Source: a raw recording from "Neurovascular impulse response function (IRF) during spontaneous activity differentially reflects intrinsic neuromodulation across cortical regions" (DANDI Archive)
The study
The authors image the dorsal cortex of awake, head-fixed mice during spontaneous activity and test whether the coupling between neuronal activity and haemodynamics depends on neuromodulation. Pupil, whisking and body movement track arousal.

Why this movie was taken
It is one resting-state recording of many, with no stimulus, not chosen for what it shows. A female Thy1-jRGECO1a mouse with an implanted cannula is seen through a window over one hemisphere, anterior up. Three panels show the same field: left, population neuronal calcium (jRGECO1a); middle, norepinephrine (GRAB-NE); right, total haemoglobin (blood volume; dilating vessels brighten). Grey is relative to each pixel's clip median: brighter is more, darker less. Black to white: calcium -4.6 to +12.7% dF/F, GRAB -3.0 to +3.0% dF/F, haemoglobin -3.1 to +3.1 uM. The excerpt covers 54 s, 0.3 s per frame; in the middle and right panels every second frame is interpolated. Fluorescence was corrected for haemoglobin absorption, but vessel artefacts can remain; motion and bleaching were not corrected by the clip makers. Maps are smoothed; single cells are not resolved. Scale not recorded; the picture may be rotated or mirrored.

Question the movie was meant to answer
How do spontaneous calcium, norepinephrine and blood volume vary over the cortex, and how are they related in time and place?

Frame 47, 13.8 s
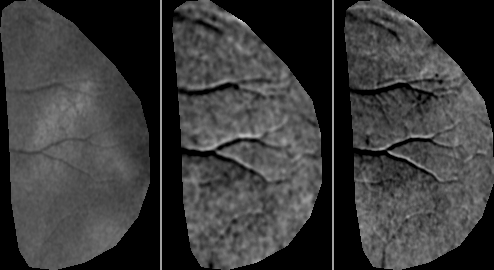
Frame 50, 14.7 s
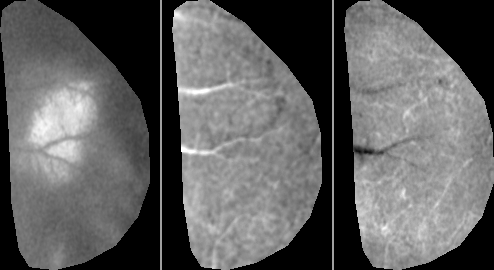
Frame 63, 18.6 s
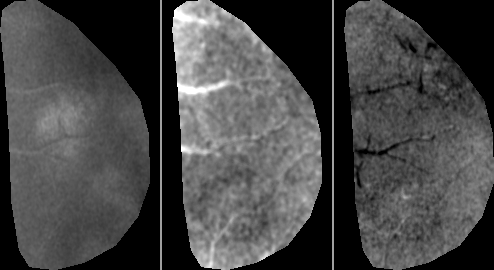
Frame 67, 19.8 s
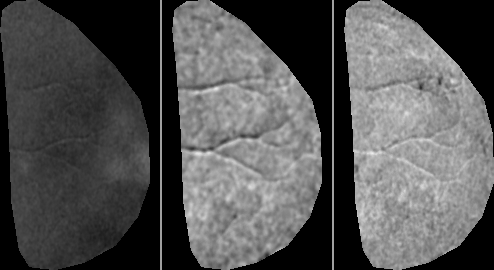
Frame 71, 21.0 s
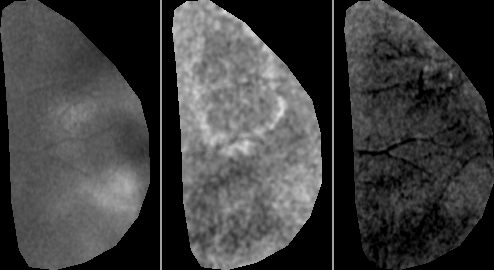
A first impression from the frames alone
Central-medial bursts repeatedly begin in or just after a hemisphere-wide blood-volume trough. Seen: blood volume is widely low at 13.8, 18.6, 21.0, 35.4, 38.4 and 49.2 s, and modestly low at 29.1 s. Each time the central-medial population is already starting to fire or surges within about a second. Vessel-displacement edges accompany several of these (13.8, 35.4, 38.4, 49.2 s). Not every case fits: the 15.6 and 41.4 s bursts start near median blood volume, and the troughs at 6.0, 24.0-24.6 and 43.8-44.4 s have no central-medial burst. Established: neurovascular dilation lags firing, so a fall at or before onset is not the response to that burst. Inference: movement preparation may move blood mechanically (muscle contraction, venous or intracranial pressure, brain motion) or constrict vessels just as sensorimotor cortex is recruited. The large shared swings would then partly be bodily events that precede neural activity, which could explain why hemisphere-wide calcium and blood are only weakly related.

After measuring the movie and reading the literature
Blood-volume dips at burst onset: weak, not repeated
In one 54-second recording the blood volume of the cortex was below its middle value at 11 of 14 moments when a patch of cortex became active, but not for the strongest bursts, not clearly beforehand, and not reliably in four other recordings, so it does not show that a body event comes before the activity.

The reader saw cortex-wide blood volume fall at the start of bursts in a central-medial patch and proposed that a bodily event moves blood before neurons fire. The test that claim needs most, order within a second, cannot be run: blood volume is sampled every 0.6 s and movement is given as 2-s means. The repeat test came out against it: 0 of 4 other calcium clips show it reliably.

The low points are real. Global haemoglobin is 1.1 to 2.0 uM below median at 13.8, 18.6, 21.0, 35.4, 38.4 and 49.2 s, in the median pixel as well as the mean.

The association is weak. Counting every onset above 2% dF/F, blood volume is below median at 11 of 14 (7 expected, p=0.012) and below -1 uM at 5 of 14 (2.1 expected, p=0.029). For onsets above 3.5% it is 7 of 10 and 1 of 10, and above 5%, 4 of 5 and 0 of 5, none significant. Troughs in the 0.9 s up to onset are at chance (5 of 14 against 4.4), and 6 of 10 troughs have a burst near them against 46% expected. Blood volume 0.6-0.9 s before onset is slightly above average. So the low is at onset, in one clip, mainly for weak onsets.

Two further recordings of the same mouse lean the same way (pooled -0.19 z, n=28, p=0.09); one other mouse is flat and another reversed. Pooled power for a 0.5-z dip is about 80%, but only 28-64% in single clips, so a small effect in this mouse is not excluded.

I favour chance alignment with fast global swings (autocorrelation -0.32 at 1.2 s) and selection by eye, helped a little by ordinary coupling. Past calcium predicts blood volume in this clip (r 0.44-0.45, lags from 0.3 s), but explains only -0.16 of the -0.65 uM onset low; -0.49 remains (p=0.013, uncorrected). That is against me, as is failure of the fit in other mice.

Processing could contribute: sampling every 0.6 s can alias breathing, interpolation fills alternate frames, no motion was corrected, and a 54 s excerpt holds few events. Vessel edges shift at 13.8 s, and removing motion terms halves the onset low, though that regression is rough.

Intracranial pressure rising before locomotion is published (PMC8802326); a bodily cause here is untested. The source paper was not found; its record does not mention this.

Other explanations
(1) A bodily event (pressure, muscle tension) lowers blood volume at or before firing. For: the onset residual of -0.49 uM (p=0.013); intracranial pressure rises before locomotion in head-fixed mice (PMC8802326); 2-s movement bins are highest at 14-16, 34-36 and 50-52 s, near large bursts. Against: HbT not low 0.6-0.9 s before onset, future calcium not anticipated (r 0.01), chance trough-to-burst rate, opposite sign in rec_16137780. Deciding test (10 Hz HbT and accelerometer, EMG or pressure) cannot be run here. About 0.12.
(2) Brain shift or focus artefact. For: strong vessel-edge shift at 13.8 s (97th and 96th percentile); seven motion terms fit 29% of HbT variance in-sample, and the onset low falls from -0.66 to -0.34 uM, p=0.05. Against: vertical shift against HbT r -0.03; HbT-panel shift is small to average at 18.6, 21.0 and 38.4 s (13th-53rd percentile), though the GRAB panel gives 63rd at 38.4 s. The template is rough (peak r2 0.44; panels r=0.64) and its HbT version correlates with the burst signal (r 0.58), so this regression is not a clean motion test. No raw-frame registration possible. About 0.15.
(3) Aliased breathing or another fast rhythm at 0.6 s sampling (Nyquist 0.83 Hz): could create the fast swings; not testable; feeds the chance account.
(4) Calcium cross-talk from imperfect haemoglobin correction, which would brighten calcium when HbT is low: zero-lag correlation is slightly positive (0.09-0.11), so unlikely. About 0.05.

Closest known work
Nearest: PMC8802326 (opened), a how-to review: fidgeting drives much spontaneous haemodynamics, and intracranial pressure rises before locomotion onset. Same: a bodily pressure change can come before movement. Differs: no hemisphere-wide blood-volume fall at local calcium-burst onset in the passages read. Left as new: only that fall, which is not established here.
PMC4922613 (opened by passages): large global haemodynamic fluctuations in awake visual cortex, correlated with pupil; visual stimulation, no pre-burst trough in the passages read.
PMC11177117 (opened by passages): method.
PMC10942541 (opened by passages): locomotion-related meningeal deformation and minor pressure rise; no cortical blood-volume trough in the passages read.
PMC7758068 (abstract only): blood volume in sleep.

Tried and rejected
Six absolute thresholds and seven standardised thresholds with two silence criteria: nominal significance only at the lowest thresholds in the main clip and at one in rec_16137827; with six-frame silence the main-clip effect disappears (n=5-8). Trough-to-burst rate and trough-before-onset count: chance. HbT predicted from future calcium: r 0.01 in the main clip, but 0.23 in rec_16137827 and 0.52 in rec_16137780, where HbT leads calcium with a positive correlation (peaks at -0.6 s, 0.51 and 0.57): early HbT change exists there, of opposite sign to the claim. Withdrawn: my statement that half of the onset low is predicted by earlier calcium (it is about a quarter). Withdrawn: 96% power as a general figure; it held for a 1-z dip in the main clip only.

